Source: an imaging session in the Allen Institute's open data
# A motor cortex neuron meets a fourfold rise in price without firing more

For nineteen minutes, one neuron in a mouse's motor cortex moved a water spout. The more active the cell was, the faster the spout approached the mouth. Experiments of this kind usually show the chosen neuron growing more active and the spout arriving sooner. Here the spout took longer and longer, and the mouse missed seven of her last twenty trials.

The main cause lay in the apparatus. The amount of activity needed to earn one drop rose fourfold during the session, and the neuron's average output stayed level. What the task did shape was timing: bursts were more likely to start when a trial opened and were cut short when the spout arrived. Stimulating the surrounding cortex with light showed that this neuron, like other active cells, is suppressed from nearby, and about as strongly after the task as before it.

## The circuit and the experiment

Layer 2/3 of motor cortex contains excitatory pyramidal neurons that receive input from sensory cortex and thalamus, connect with one another, and drive the deeper layers that send commands out of the cortex. Local inhibitory neurons hold them in check. A brain–computer interface makes one of these pyramidal cells, the conditioned neuron, the sole cause of an outcome, so the link between activity and reward is known.

The mouse was a 19-week-old female in her fifth logged session. Her excitatory neurons made the calcium indicator jGCaMP8s, which brightens when a cell fires. One plane in primary motor cortex, 155 µm deep, was imaged 58 times a second and yielded 142 clearly active cells. Activity is given as ΔF/F, the fractional rise in fluorescence above baseline. Distances assume a field 1 mm wide.

Each of 101 trials began with the spout withdrawing and a tone sounding. The conditioned neuron then had ten seconds to bring the spout back, which took about 13 motor steps. After a reward, the cell had to fall quiet before the next trial could begin. Four minutes of rest were recorded on either side of the task. Before and after all this, a laser stimulated 50 sites one at a time, about 20 times each per block. Each pulse was aimed at a single neuron and acted through the light-gated channel ChRmine.

In a study of this task across ten mice, conditioned neurons chosen for weak responses at trial onset roughly doubled their response within 40 trials, while most other cells changed little (Daie and colleagues, 2026, bioRxiv preprint). The findings below come from one session that went differently.

## 1. The price rose and the neuron's output did not

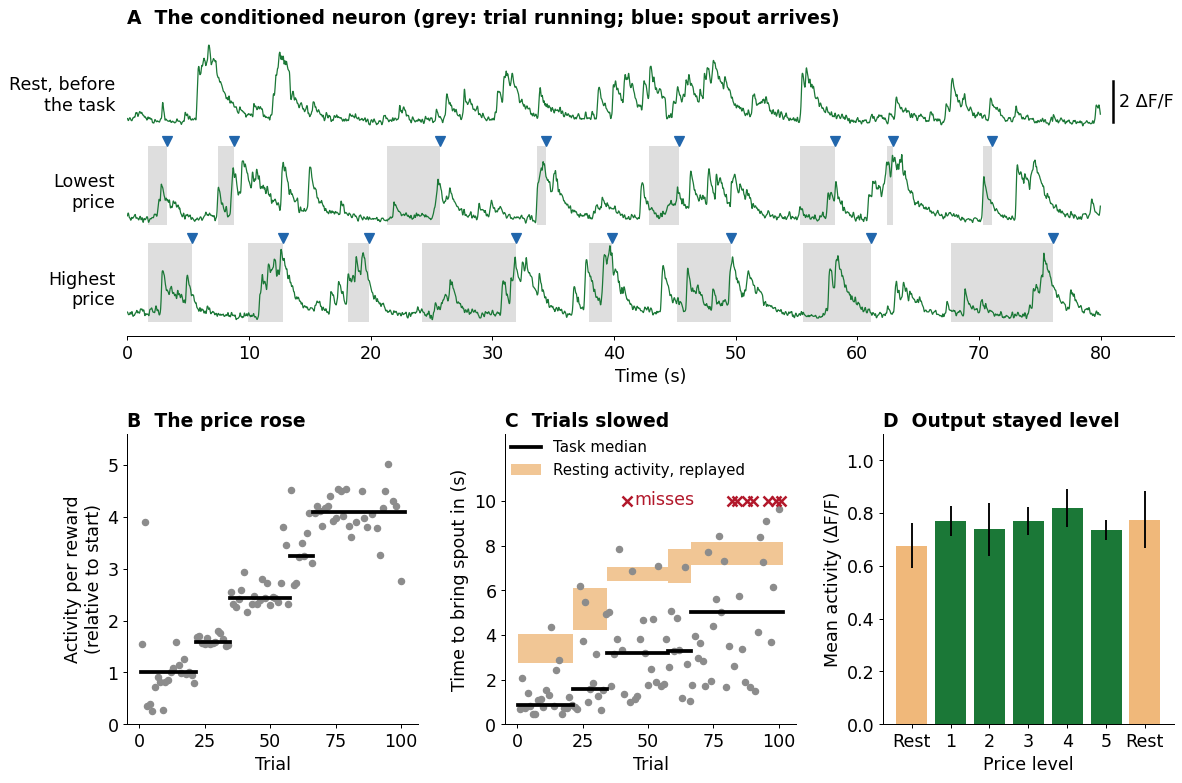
The conditioned neuron was one of the two brightest cells in the field and was busy even at rest, bursting about ten times a minute (panel A). The spout followed it with a delay of roughly 0.15 s. Its accumulated activity accounted for the outcome of 100 of the 101 trials, once one allows for a changing price, meaning the summed activity needed to bring the spout in.

That price climbed a staircase (panel B). Relative to the opening trials, it became 1.6 times higher after trial 21, 2.4 times after trial 34, 3.3 times near trial 57 and 4.1 times after trial 66. Fading of the signal cannot explain this, because the cell's baseline dimmed by only about 7% and its peaks by 2%. The similarly sized, mostly abrupt steps suggest that the experimenter deliberately made the task harder, although no such change is logged. The median time to bring the spout in, counting misses as ten seconds, lengthened from 0.85 s to 5.0 s (panel C).

The neuron did not answer by doing more (panel D). Its mean activity was 0.77 ΔF/F at the lowest price and 0.74 at the highest. At rest it was 0.68 before the task and 0.78 after, each uncertain by about 0.1. The cell spent 31% of its time strongly active before the task, 35% during it and 33% afterwards. Bursts may have grown slightly taller relative to the fading baseline, but they became no more frequent. Activity in the last second before arrival did rise, from 1.0 to 1.9 ΔF/F. The price alone explains this, since resting activity put through the same rules shows the same rise.

One plausible reason for the level output is lack of headroom. A cell already active a third of the time may have little more to give, and a saturating indicator could hide extra spikes within its largest bursts. Another is lack of pressure, since the mouse won 80 of the first 81 trials without any increase. Because the pauses between trials shortened, her income even rose, from 3.5 rewards a minute in the first 21 trials to 6.2 in the next 60.

## 2. Trial onset started bursts

A level average does not mean that the neuron ignored the task. Its resting activity, replayed through the same rules, would have brought the spout in more slowly at every price. At the lowest price the replay needed 2.8–4.0 s against the real 0.85 s, and at the highest 7.2–8.1 s against 5.0 s. The ranges reflect whether slow drift in brightness is corrected.

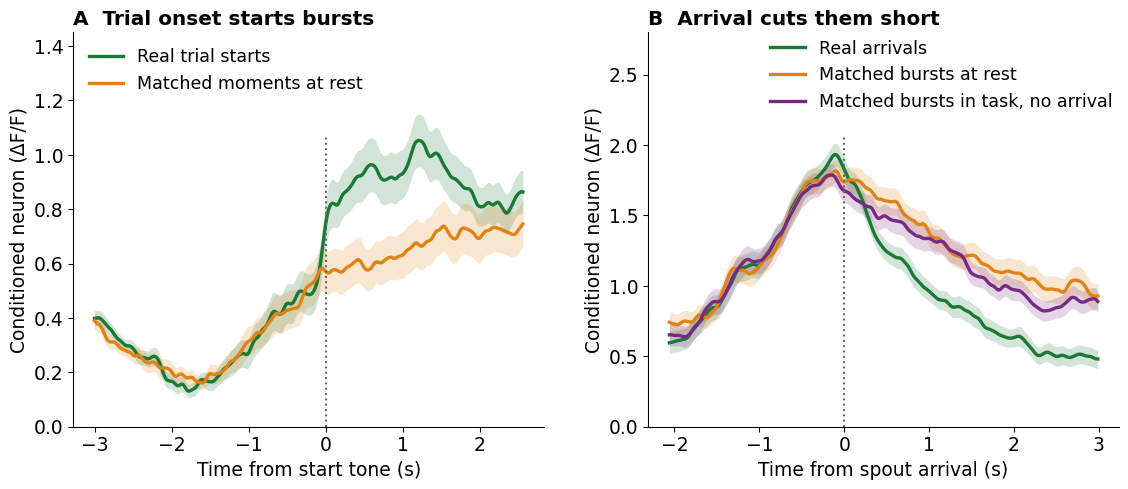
Part of the advantage came at the very start of the trial (panel A). The neuron jumped by more than 0.3 ΔF/F at 42% of trial starts. The rule that the cell must first be quiet creates a dip and recovery by itself, so the fair comparison is with moments at rest that had the same recent history. Only 20% of those were followed by such a jump. The neuron's start response was among the strongest in the field, and dozens of other cells also responded.

This response was not acquired during the session. It measured 0.35 ΔF/F in the first ten trials and 0.36 over all trials, and if anything it faded at the highest price. The rise began slightly before the tone, around the time the spout withdraws. The likely source is sensory or movement-related input that already reached this patch of cortex, whether by nature or through earlier training.

The head start mattered mainly while rewards were cheap. Task activity replayed from arbitrary moments took twice as long as real trials at the two lowest prices, but 5.9 s at the highest, not reliably slower than the real 5.0 s. The remaining advantage probably came from more evenly spaced bursts. Silences longer than ten seconds filled 13% of the task and about 30% of rest.

Timing was a modest advantage on top of a generous baseline. Resting activity alone would have won about 90% of trials at the lowest price and 55–64% at the highest. A high success rate with such a lively cell is therefore weak evidence of learning.

## 3. The spout's arrival cut bursts short

The neuron is bound to be active just before the spout arrives, since it causes the arrival, and any burst must eventually end. The informative comparison is with bursts that had the same shape over the preceding two seconds but brought no water (panel B above).

Those bursts carried on. In the following second, the cell's estimated firing, corrected for the slow decay of the calcium signal, remained at 50–60% of its earlier level. This held both at rest and elsewhere in the task. After a real arrival it fell to 24% (p < 0.001 against either comparison). The curves separated within half a second, as the mouse began to drink. Brain movement accounted for very little of this cell's variation and is an unlikely cause.

The cut-off was less clear in the first 21 trials, when the neuron often kept firing through the reward and could not be distinguished from its resting self. The wait between reward and the next trial also fell, from a median of 10.8 s in those trials to 4.1 s at the highest price. It is tempting to conclude that the mouse learned to switch the cell off. However, the cut-off showed no steady trend across trials, and the level that the apparatus accepted as quiet appears to have risen along with the price.

Three mechanisms would fit. The mouse may stop whatever action drives the cell once water is within reach, or drinking may recruit inhibition that ends the burst. The moving spout may also excite the cell, as its withdrawal seems to, so that this input ends when the spout stops. Any of these would make the neuron look like a controller that works until it is paid.

Late in the session this arrangement faltered. At the same top price, the mouse won 15 trials in a row and then only 13 of the last 20, a rate within reach of resting activity alone. The neuron's long silences had returned, and its slight dimming could account for only one or two of the misses. The mouse still typically licked within 0.09 s of arrival, and about as many times as before.

Waning effort or arousal is a reasonable guess, but no pupil or body-movement measurements were available to test it. The neuropil, the mesh of axons and dendrites between cell bodies, gave no sign of it. Its brightening at trial onset fell from 8% in the first 21 trials to 5%, then held steady through the misses.

## 4. The population changed hands at reward

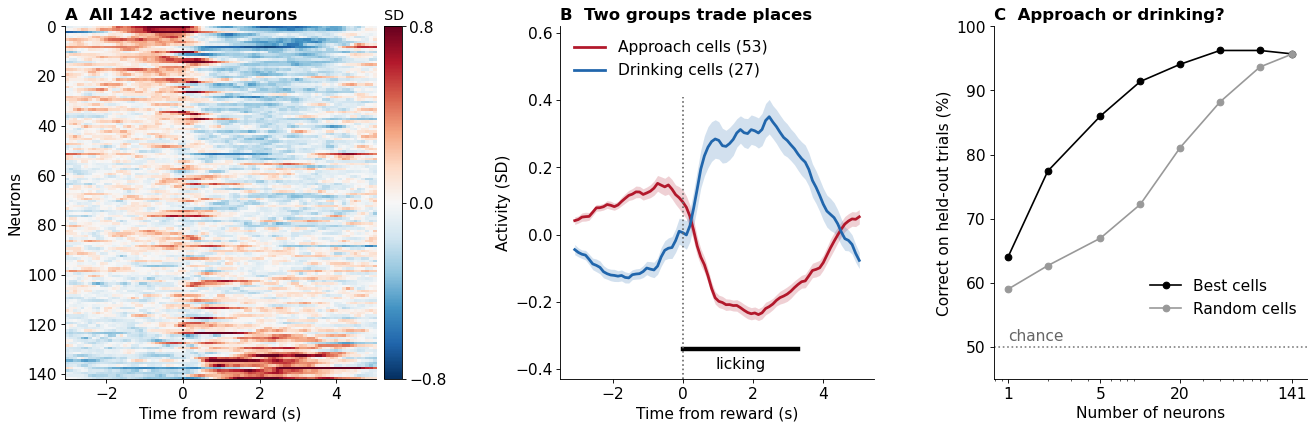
Only one neuron mattered to the apparatus, yet 99 of the 142 cells (70%) followed some phase of the trial more closely than time-shifted records would allow. The clearest division was between the spout's approach and the roughly three seconds of licking that followed (panels A and B). Fifty-three cells were more active during approach and 27 during drinking, where chance would give one or two in total. Forty-three cells, some from each group, also gave a brief peak around the moment of reward.

The approach cells fell to or below their resting level during drinking. The neuropil dimmed too, on all 93 rewarded trials and by 9% on average. The conditioned neuron's cut-off thus coincided with a broad change in the state of the local circuit. Drinking cells were scattered among approach cells: a cell's nearest classified neighbour belonged to its own group 55% of the time, the same as chance.

A few cells sufficed to tell approach from drinking in half a second of activity from held-out trials (panel C). The best five gave 86% correct and the best ten 91%. Twenty random cells gave 81%, and all 141 cells other than the conditioned neuron gave 96%. The change was so widespread that the neuropil's average brightness alone gave 90%.

These counts deserve caution, because the brain moves when a mouse licks. They already exclude the four largest movement-like patterns in the background tissue, which by themselves identified the phase 75% of the time. A harsher correction, which probably also removes real shared activity, left 16 approach cells, 22 drinking cells and 74% accuracy. Both groups survive, but their two-to-one ratio is uncertain. Changes in blood flow could also contribute to the neuropil's dimming.

## 5. The groups were held together by the task

If approach and drinking cells were rival assemblies that inhibit each other, they should also alternate when the mouse is idle. They did not. The average correlation between members of opposite groups was −0.05 during the task, as their definition implies, but 0.002 at rest beforehand and 0.01 afterwards. Within each group, correlations of 0.06–0.09 during the task shrank to 0.01–0.02 at rest.

The population as a whole was loosely coupled. The average pair correlated at about 0.01, and the strongest shared pattern carried only 5–6% of the variance. Imaging noise lowers these figures, particularly for dim cells. Yet even the bright conditioned neuron had no close partner. Its highest correlation with another cell during the task was 0.23, and the rest of the population together predicted only about 9% of its fluctuations in held-out data.

The simplest reading is that inputs from elsewhere, related to waiting and to drinking, sort these cells into temporary groups. Most of what triggers an individual burst in the conditioned neuron lies outside the cells sampled here.

## 6. Stimulating one spot suppressed its surroundings

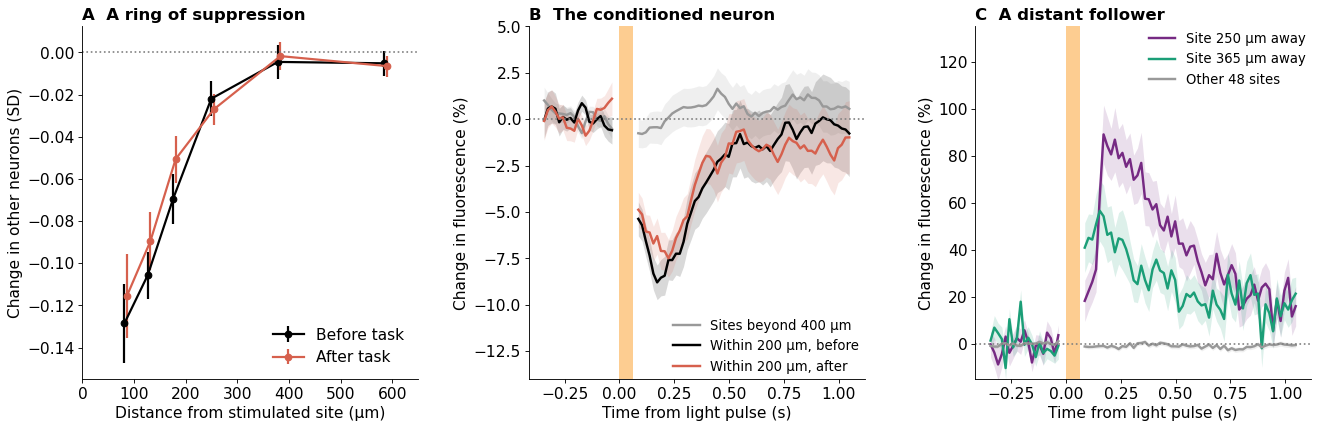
A 62 ms light pulse reliably excited a target at 42 of the 50 sites, typically doubling its fluorescence. Excitation spilled over to about a third of active neighbours lying 15–30 µm away. Farther out, the sign reversed (panel A, in units of each cell's trial-to-trial standard deviation).

Cells 60–200 µm from the spot were suppressed, on average, at 48 of the 50 sites. Of the 138 cells tested at that range, 114 showed a net decrease. The dip was small, about 1.7% of a typical cell's fluorescence. It was deepest 0.19 s after light onset, had half recovered by 0.38 s, and was all but absent beyond about 300 µm.

The conditioned neuron was among the most suppressed cells. Seventeen of the 20 sites lying 40–200 µm away lowered its activity, with an average drop of about 6% across the 20 (panel B, which omits one closer site). Its chance of a clear rise just after the pulse was 9%, compared with 17% after pulses at distant sites. This need not reflect special wiring, because only a firing cell can be seen to fall silent. The ten other cells with the clearest signals dropped by 2–7%.

The dip behaves like a real loss of firing. It deepened after the light went off, was present without any correction for background fluorescence, and was two to three times larger in active cells than in quiet ones. A narrow excitatory centre with a wider suppressive surround is also known from auditory and parietal cortex (Khoury, Ferrone and Runyan, 2025, Journal of Neuroscience). The usual explanation is that pyramidal cells recruit inhibitory neurons, which contact most of their neighbours.

One result argues against crediting the targeted cell alone. Suppression did not scale with the target's response, and it was just as strong at the eight sites where no responding target was found. The nearby neuropil brightened even where targets were weakest, so the light probably also excited cells above or below the imaged plane. It may have driven inhibitory neurons directly, since viruses with the CaMKIIα promoter used here can express in them (Veres and colleagues, 2023, eNeuro). The ring is best regarded as the response to activating a small volume of cortex.

## 7. A few distant cells were repeatedly excited

Excitation at a distance was rare. Among 6,838 pairings of a site with a cell more than 60 µm away, ten showed clear excitation both before and after the task. Shuffled trials gave 0.2 such pairs on average and never more than two. The ten spanned about 190 to 560 µm, so they lay at or beyond the edge of the suppressed ring. Most raised the cell's fluorescence by 12–25%.

The strongest responder followed two separate sites (panel C). It responded to 26 of 41 pulses delivered 250 µm away and to 16 of 41 delivered 365 µm away, by a criterion that pulses elsewhere met 5% of the time. For the nearer site, its steepest rise came about 0.15 s after light onset, some 90 ms after the light had gone off.

That delay is hard to explain by light striking one of the cell's own branches. It suggests synaptic input building up over a burst, or a relay through another neuron. Direct activation of a branch remains possible for the faster responses. The overall pattern fits a circuit in which inhibition is spread widely and thinly, while excitation strong enough to fire a cell runs along a few specific routes.

## 8. The ring of suppression was much the same after the task

Targets responded almost identically in the two stimulation blocks, with a median after-to-before ratio of 1.00 and a correlation across sites of 0.94. The suppressive ring measured 0.095 standard deviations before the task and 0.085 after (p = 0.27). Suppression of the conditioned neuron was 6.6% before and 5.6% after, also not a reliable change. Ninety-three rewards had not detectably freed the cell from its neighbours' restraint.

The detailed pattern of effects agreed as well across the task as it did between two halves of one block. Both correlations were only about 0.1, however, because most individual effects are far smaller than the noise. Changes at particular connections could easily have been missed. The strongest distant link, for instance, succeeded on 16 of 20 pulses before the task and 10 of 21 after, a borderline difference. The site closest to the conditioned neuron, 24 µm away, raised its fluorescence by 20% before the task and not at all afterwards. At that range stray light can excite a cell directly, so a slight shift of the tissue could explain the loss.

Daie and colleagues found that local connectivity changed from one day to the next in mice that learned to raise a conditioned neuron's activity. Here neither the neuron's average output nor its average suppression changed, which is compatible with their account but cannot test it. A guess worth checking in other sessions is that the circuit first uses the responses it already has, and rewires only when those stop earning enough reward. This mouse may have reached that point only in her last twenty trials.

